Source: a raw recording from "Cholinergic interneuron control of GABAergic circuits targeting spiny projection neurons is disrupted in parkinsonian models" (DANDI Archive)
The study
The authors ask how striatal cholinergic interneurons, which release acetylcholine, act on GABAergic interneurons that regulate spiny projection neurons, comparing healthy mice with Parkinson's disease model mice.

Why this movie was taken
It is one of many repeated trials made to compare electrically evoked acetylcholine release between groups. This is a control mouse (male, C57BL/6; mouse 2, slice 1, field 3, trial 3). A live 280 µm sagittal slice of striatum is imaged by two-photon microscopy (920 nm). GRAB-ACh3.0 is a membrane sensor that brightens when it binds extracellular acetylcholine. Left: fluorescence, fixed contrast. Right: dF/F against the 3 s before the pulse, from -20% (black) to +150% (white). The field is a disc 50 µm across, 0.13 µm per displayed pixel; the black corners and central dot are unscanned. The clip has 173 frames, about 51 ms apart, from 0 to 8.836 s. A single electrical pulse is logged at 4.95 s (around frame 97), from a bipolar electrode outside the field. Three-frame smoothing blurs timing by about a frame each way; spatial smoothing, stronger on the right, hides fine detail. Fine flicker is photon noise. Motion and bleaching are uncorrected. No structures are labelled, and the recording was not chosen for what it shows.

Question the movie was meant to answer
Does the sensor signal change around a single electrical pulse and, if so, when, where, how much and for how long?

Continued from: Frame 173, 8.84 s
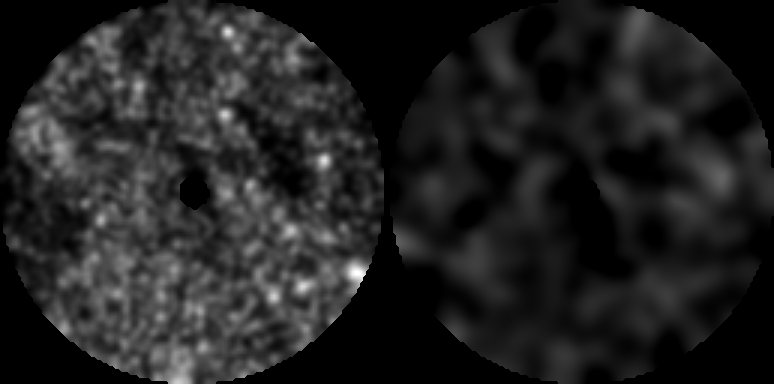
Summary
Striatal cholinergic interneurons spread acetylcholine through dense axons with many release sites, and acetylcholinesterase limits how long each release lasts. From 0 to 4.83 s the neuropil rested: GRAB-ACh3.0 showed only brief, local flicker with the timing of photon noise, although steady tonic acetylcholine would be hidden in the baseline. Around the pulse at 4.95 s, sensor across the neuropil brightened almost together, first visible at 4.88 s because smoothing pulls the onset early. The field averaged 53–57% dF/F at 4.98–5.03 s, with most places between about 30% and 80%. Many cholinergic axons probably released together, excited directly or through other stimulated fibres. Clearance was winning by 5.09 s. The signal then lost about a quarter of its height per frame, a single exponential with a time constant near 0.18 s, reaching about 6% at 5.45 s and baseline by 5.6–5.7 s. That decay probably mixes enzymatic removal, dilution and sensor unbinding. The neuropil then stayed at rest to 8.84 s, with no second release or broad undershoot. Overall fluorescence drifted down by several percent, mostly in the first 1.5 s, probably by bleaching.

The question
Yes, clearly for this trial. The sensor rises once around the pulse, beginning at 4.88–4.93 s, peaking at 4.98–5.03 s and returning to baseline by about 5.6–5.7 s. The rise spans nearly all sensor-bearing neuropil, averaging 57% dF/F at its peak, with 110–130% past the end of the sensor-poor band; that band and the larger dim area respond much less. The centre seems to lead the rim by a frame, but so it does in four other fields imaged the same way, so scan order is the likely cause and outward spread is not shown. Frames at 4.16, 5.03 and 5.45 s show rest, peak and near-recovery. The answer is only partial for exact onset, spatial spread and absolute acetylcholine, given smoothing, scan order and uncalibrated dF/F. One control trial cannot compare healthy with parkinsonian mice or prove the release mechanism.

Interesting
1. The neuropil past the band's end responds most strongly from 4.98 to 5.19 s. Its absolute brightening is also the largest, about twice the field average from a similar resting level, so lower background alone does not explain it. Denser or more active cholinergic varicosities could, as could more responsive sensor. The difference within this trial is fairly secure; its cause is not. Repeated trials, saturating acetylcholine to normalise the sensor, and later staining for the vesicular acetylcholine transporter would help.

2. The signal loses half its height within about 0.13 s of its peak, so sensor unbinding does not hold it up for longer than that. Two other control fields decay as quickly, but one control field takes about 0.7 s, so the pace differs between fields and something other than the sensor may set it. In other striatal slices, inhibiting acetylcholinesterase prolongs such signals without raising the single-pulse peak [PMC13449880]. Whether enzyme activity differs between these fields is unknown; a partial block in fast and slow fields would test it, and brief acetylcholine puffs on sensor-expressing cells would measure unbinding.

3. No broad dip follows the transient: a field-wide fall of more than about 2% lasting 0.3 s would have shown. Cholinergic interneurons may not pause here, or tonic acetylcholine may be too low to show one. Recording their firing during imaging, and applying a muscarinic antagonist to reveal tonic sensor signal, would separate these.

